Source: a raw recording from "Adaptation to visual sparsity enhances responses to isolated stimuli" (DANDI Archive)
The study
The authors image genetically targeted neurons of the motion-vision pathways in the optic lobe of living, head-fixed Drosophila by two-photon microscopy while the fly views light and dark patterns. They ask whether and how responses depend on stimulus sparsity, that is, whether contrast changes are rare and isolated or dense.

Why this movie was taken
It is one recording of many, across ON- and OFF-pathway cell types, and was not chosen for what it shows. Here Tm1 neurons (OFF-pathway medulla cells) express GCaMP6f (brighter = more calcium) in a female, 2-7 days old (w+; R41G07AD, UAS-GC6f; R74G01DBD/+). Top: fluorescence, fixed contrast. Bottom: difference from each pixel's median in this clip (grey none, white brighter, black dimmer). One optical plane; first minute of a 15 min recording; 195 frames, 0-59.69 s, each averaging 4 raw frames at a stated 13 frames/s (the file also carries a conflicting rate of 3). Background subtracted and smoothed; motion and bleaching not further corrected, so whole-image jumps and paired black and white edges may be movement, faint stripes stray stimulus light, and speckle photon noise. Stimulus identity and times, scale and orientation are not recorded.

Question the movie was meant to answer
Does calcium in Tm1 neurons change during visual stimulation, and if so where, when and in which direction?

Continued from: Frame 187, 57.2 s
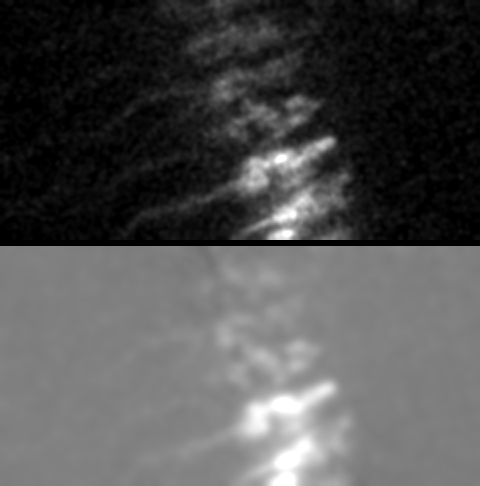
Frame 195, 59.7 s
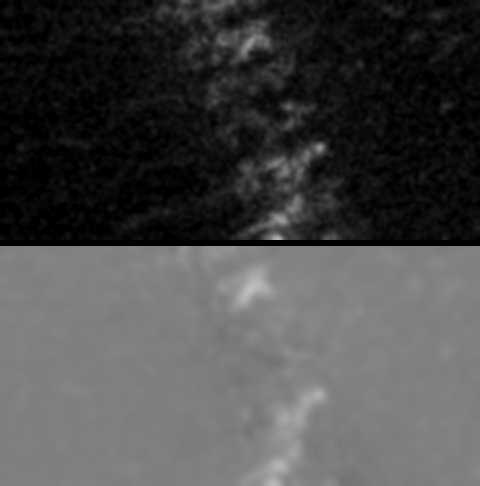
The Tm1 cells finish the sweep, fall to a shared low state within about a second, and then one upper cell responds largely by itself. At 57.5 s the upper terminals are already near their medians while the lower-middle and lowest ones stay strongly raised, so the upper columns again recover first. By 58.2 s nearly all are close to rest, as expected if OFF drive stops and calcium clears.

The uppermost well-resolved terminal rises at 58.5 s, mainly in its distal boutons, peaks near 59.4 s and is easing at 59.7 s, while the middle one stays mostly at or below its median. This probably reflects darkening confined to its column. The lower-middle terminal regains a modest signal, mostly in its distal boutons; the row has moved little by then, so this unevenness is probably not only movement.

At the matching time 24.3 s earlier, the uppermost terminal rose only weakly, more in its proximal boutons, and the lowest terminal rose again for about 2 s after its fall; here it stays low until a slight rise at the end. So again the sweeps repeat better than single-cell activity. Over this minute, Tm1 calcium mainly rises transiently, column by column; without stimulus times, its visual cause remains inferred.

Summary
Tm1 cells relay darkening, received mainly from L2, to T5 in the lobula. From other work, each cell serves one visual column (PMC4496578). Here a row of terminals, probably lobular, begins with low calcium at 0.0 s, then brightens singly (2.2-2.5, 14.8-16.0, 21.8-23.1 s), in one brief shared rise (4.6 s), or in rapid sequences along the row. Upper terminals lead lower ones at 8.0-8.6, 20.0-20.6, 32.6-33.2, 44.6-45.2 and 56.9-57.5 s; lower ones lead at 24.6-25.2 and 48.9-49.5 s, and more weakly at 12.6-12.9 s. Corresponding sequences recur about 24.3 s apart, if the stated frame rate is right.

Incoming axons often fill with their terminals, supporting calcium entry throughout individual cells. Most rises fade within about a second, as expected from clearance and GCaMP6f decay, while some last 2-3 s (17.2-19.7, 28.3-31.4 s), probably through lasting or repeated drive. Between responses most cells rest near or below their medians (48.6, 51.1-53.5 s). The sequences fit dark edges crossing neighbouring receptive fields in opposite directions, but that cause is inferred.

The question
The movie answers this partly. Calcium in Tm1 cells clearly changes, mainly as transient increases in terminals and their axons, singly or in sequence. At 20.6 s the lowest terminal is strongly raised while the upper ones are falling; at 32.9 s the lower-middle cell is bright from axon to tip; at 59.4 s an upper terminal is raised while the middle one is not. Opposite changes in neighbours that remain resolved (44.9, 49.5 s), and orders that survive alignment of the frames, are hard to explain by movement alone, although movement and refocusing distort many amplitudes. Values below the median (0.0, 48.6 s) need not be inhibition. Without stimulus records, the movie cannot show that darkening caused the rises or whether sparsity matters.

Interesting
The order of activation reverses within a 24.3 s repeat. Tm1 cells probably follow edges moving both ways, leaving T5 to extract direction. I am fairly confident of the order, less of its cause, because the tissue often shifts or refocuses at the same moments; the fly may be moving in response. Two other Tm1 recordings show similar transients without this interval, so it is not common to all recordings. Receptive-field mapping, the stimulus log and a calcium-independent second fluorophore would test this.

The sequences recur more reliably than single-cell responses: the lower-cell activity from 28.3 s has only a later, weaker counterpart at 54.8-56.3 s, and the solo upper response near 59.4 s had only a weak one at 34.2-34.5 s, in other boutons. Local input, adaptation or behavioural state could vary. I am moderately sure; the full 15 minutes, identical repeated stimuli and tracked behaviour would help.

Boutons within one apparent arbor can respond separately, as in the middle arbor at 37.2, 39.4 and 55.7 s and the lower-middle arbor at 43.1 and 46.8 s. Intermingled terminals seem likelier than local calcium control, but I am unsure. Sparse labelling with volumetric imaging would separate them.

